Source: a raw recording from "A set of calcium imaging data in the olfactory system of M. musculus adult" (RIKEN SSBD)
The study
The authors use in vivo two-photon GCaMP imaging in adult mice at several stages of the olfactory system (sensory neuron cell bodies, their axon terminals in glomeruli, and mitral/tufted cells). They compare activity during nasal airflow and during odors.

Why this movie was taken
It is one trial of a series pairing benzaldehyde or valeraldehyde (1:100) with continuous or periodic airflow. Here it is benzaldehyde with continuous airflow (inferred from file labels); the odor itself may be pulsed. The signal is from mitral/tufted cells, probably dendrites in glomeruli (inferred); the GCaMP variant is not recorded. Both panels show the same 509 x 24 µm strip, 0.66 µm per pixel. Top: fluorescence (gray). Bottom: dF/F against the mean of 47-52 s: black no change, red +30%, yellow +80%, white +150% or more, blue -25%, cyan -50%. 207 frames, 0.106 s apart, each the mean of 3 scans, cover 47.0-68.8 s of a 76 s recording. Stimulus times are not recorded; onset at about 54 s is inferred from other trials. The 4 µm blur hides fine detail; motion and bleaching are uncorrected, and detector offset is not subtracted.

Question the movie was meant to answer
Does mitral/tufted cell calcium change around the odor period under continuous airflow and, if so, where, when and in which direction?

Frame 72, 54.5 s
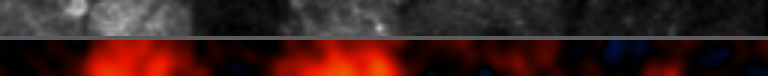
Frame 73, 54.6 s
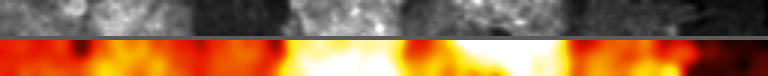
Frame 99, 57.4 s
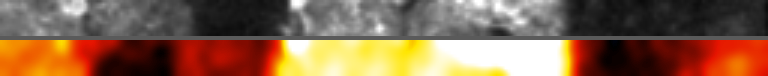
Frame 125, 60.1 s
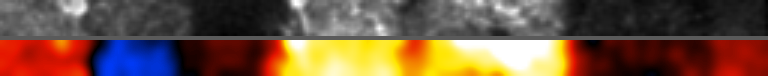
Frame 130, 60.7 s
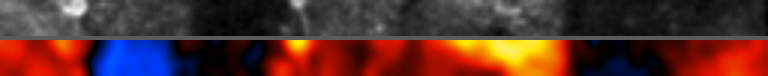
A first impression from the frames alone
One presumed glomerular unit switches from early excitation to suppression that is still deepening at the end. Seen: the block is among the first excited at 54.5 s, reaches about +75% by 55.0 s, crosses its pre-odor mean near 58.0 s while strong neighbours still pulse, and reaches about -35 to -40% by 68.8 s with no recovery. Its borders stay sharp, and dendrites beyond the cell body return to their mean. Earlier notes report the same reversal in a companion benzaldehyde trial labelled continuous airflow, but only a shallow, recovering dip in valeraldehyde trials. Known: mitral/tufted glomeruli can be suppressed during or after odor. Inference: the odor may switch off a tonic sensory or airflow-driven input, or recruit unusually long inhibition (GABA-B, dopaminergic short-axon cells, presynaptic inhibition). Suppression that starts during the odor and grows for over 8 s after the inferred offset is not explained by the background.

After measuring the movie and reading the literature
After odor, one glomerulus stops following airflow
After a strong odor, one small processing unit in a mouse's smell centre dimmed well below its resting level in 3 of 3 trials, and in the one such trial with rhythmic airflow it stopped following the air rhythm for a few seconds while its strongest-responding neighbour kept following it.

What could not be tested comes first: there was no odor-free trial, sensory terminals were not imaged, and each odor has one periodic-airflow movie. The cause is inferred.

The mouse olfactory bulb is tiled with glomeruli, each fed by one type of sensory neuron. Resting glomeruli carry a signal driven partly by airflow (PMC13116878).

In this movie one glomerulus-sized block, about 60 µm long, is excited early by benzaldehyde, fades while its neighbours still pulse, crosses its resting level at 58.0 s and ends 53% below it in the linearised gray panel, about 35% in the color panel. The fall is slowing but unfinished. It is confined to the block. Drift is at most one pixel in x, and the next trial starts bright, so bleaching or focus is an unlikely cause, although the late image matches best with a 2-pixel shift in y.

The deep fall occurs in 3 of 3 benzaldehyde and 0 of 3 valeraldehyde movies. After valeraldehyde another strongly driven block, B3, falls instead in 3 of 3. Each odor thus picks a different glomerulus, though not every strongly excited block falls.

Periodic airflow lets us ask whether the dimmed block still follows air. After benzaldehyde (1 of 1 movie) its air rhythm drops to 0.01 of normal, at noise, while B3 keeps 0.70. A test signal inserted into the dim period is recovered, so dimness did not hide the rhythm. After valeraldehyde (1 of 1) B3 drops to 0.07 and the block keeps 1.02. In the benzaldehyde movie the rhythm returns as growing peaks on troughs at the floor.

Several measurements limit this. In the benzaldehyde movie two weak signals, the soma and B5, also lose their rhythm without deep dimming; the left region halves and B4 weakens later. B3 keeps a small rhythm after valeraldehyde. The block's rhythm rebounds to 1.70 of normal, which release from inhibition would explain at least as well as recovery from adaptation.

I favour temporary loss of airflow-driven or spontaneous input (about 65%), most likely by sensory-neuron adaptation (about 50%). Inhibition of the terminals or of the mitral/tufted cells remains possible. Elsewhere, such suppression usually accompanied reduced glutamate (PMC8059884).

An attractive extra, that rhythmic air speeds recovery, did not survive: it fits the block, but B3 recovers about as early under continuous flow.

Could processing have made it? Averaging three scans leaves 9.4 frames per second, ample for a 1.7 Hz rhythm, and blur cannot create an odor-specific local fall. The display black point can inflate percentages. The excerpt ends at 68.8 s, so recovery under continuous flow is unseen, and a 24 µm strip shows only part of each glomerulus. All movies appear to share one field of one animal. The source paper was not readable, so novelty there is unknown.

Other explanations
1. Presynaptic inhibition of the sensory terminals (GABA-B, dopamine). For: would also remove the rhythm. Against: nothing direct; would have to last many seconds. About 18%, not separable here.
2. Long postsynaptic inhibition or after-hyperpolarisation of mitral/tufted cells. For: can silence a unit, and the rebound to 1.70 in 66 fits release from inhibition. Against: peaks regrow gradually from a flat floor. About 20%.
3. Lateral inhibition from active neighbours. For: may explain the shallow valeraldehyde dip, which ends with the odor pulses, and the reduced rhythm in other regions. Against, for the deep fall: it outlasts the neighbours' pulsing. About 7%.
4. Residual odor keeping receptors adapted under continuous airflow (a variant of the main explanation). For: B3 and the right edge stay raised after benzaldehyde. Untested.
5. Artefact (bleaching, focus, motion, processing). Against: local, odor-specific in 3 of 3 versus 0 of 3 movies, mirrored in B3, bright again in trial 65. For: a 2 px y shift in the late block image. About 3-5%.

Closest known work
Nearest: PMC8059884 (opened at search terms). Glutamate and calcium imaging at M/T dendrites; suppressive calcium responses go with glutamate below baseline, and sensory adaptation is offered as one cause. Same: suppression as loss of drive. Differs: suppression was scored from odor onset to 0.5 s after offset, and the passages read do not test the plain-air rhythm. Left as new, if it holds: the seconds-long loss and return of the plain-air rhythm after odor in one glomerulus, with the odor swapping which one is hit.
PMC4585128 (opened): 30 s odor reduces later M/T glomerular odor responses for minutes, attributed to the periphery. Differs: tested with odor pulses, not airflow.
PMC13116878 (opened): basal glomerular activity depends partly on airflow and sensory firing; removed by plugging or ablation, not by odor.
PMC11908152 (opened): M/T glomeruli with non-monotonic concentration responses, modelled by inhibition; no post-odor fall in the passages read.
PMC8369031 (opened): review of adaptation; cites Lecoq 2009 (not opened).
PMC7335155 (opened): mixture antagonism in sensory neurons.
PMC5719977 (opened): mitral adaptation to background odor.
PMC4672005 (opened): mitral/tufted adaptation and perceived intensity.
PMC5960692 (opened): post-odor responses in the fly; distant.

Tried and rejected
- Bleaching, motion, focus as main causes: rejected, with no z-stack to settle the 2 px y shift.
- 'Rhythmic sniffing speeds recovery': came out against in B3, which in 68 and 69 (continuous) turns up as early as in 71 (periodic), reaching 0.57, 0.58 and 0.51 of rest at 67.6-68.8 s.
- 'Only the dimmed unit loses its rhythm': came out against; the soma and B5 lose theirs too in 66.
- Single-exponential fit of the tail: poorly bound, not used.
- Phase of the odor-locked ripple in the block against B3: did not discriminate.
- The dark gap as a unit: too dim and noisy.
- 'This unit alone reverses': rejected, B3 does so after valeraldehyde.

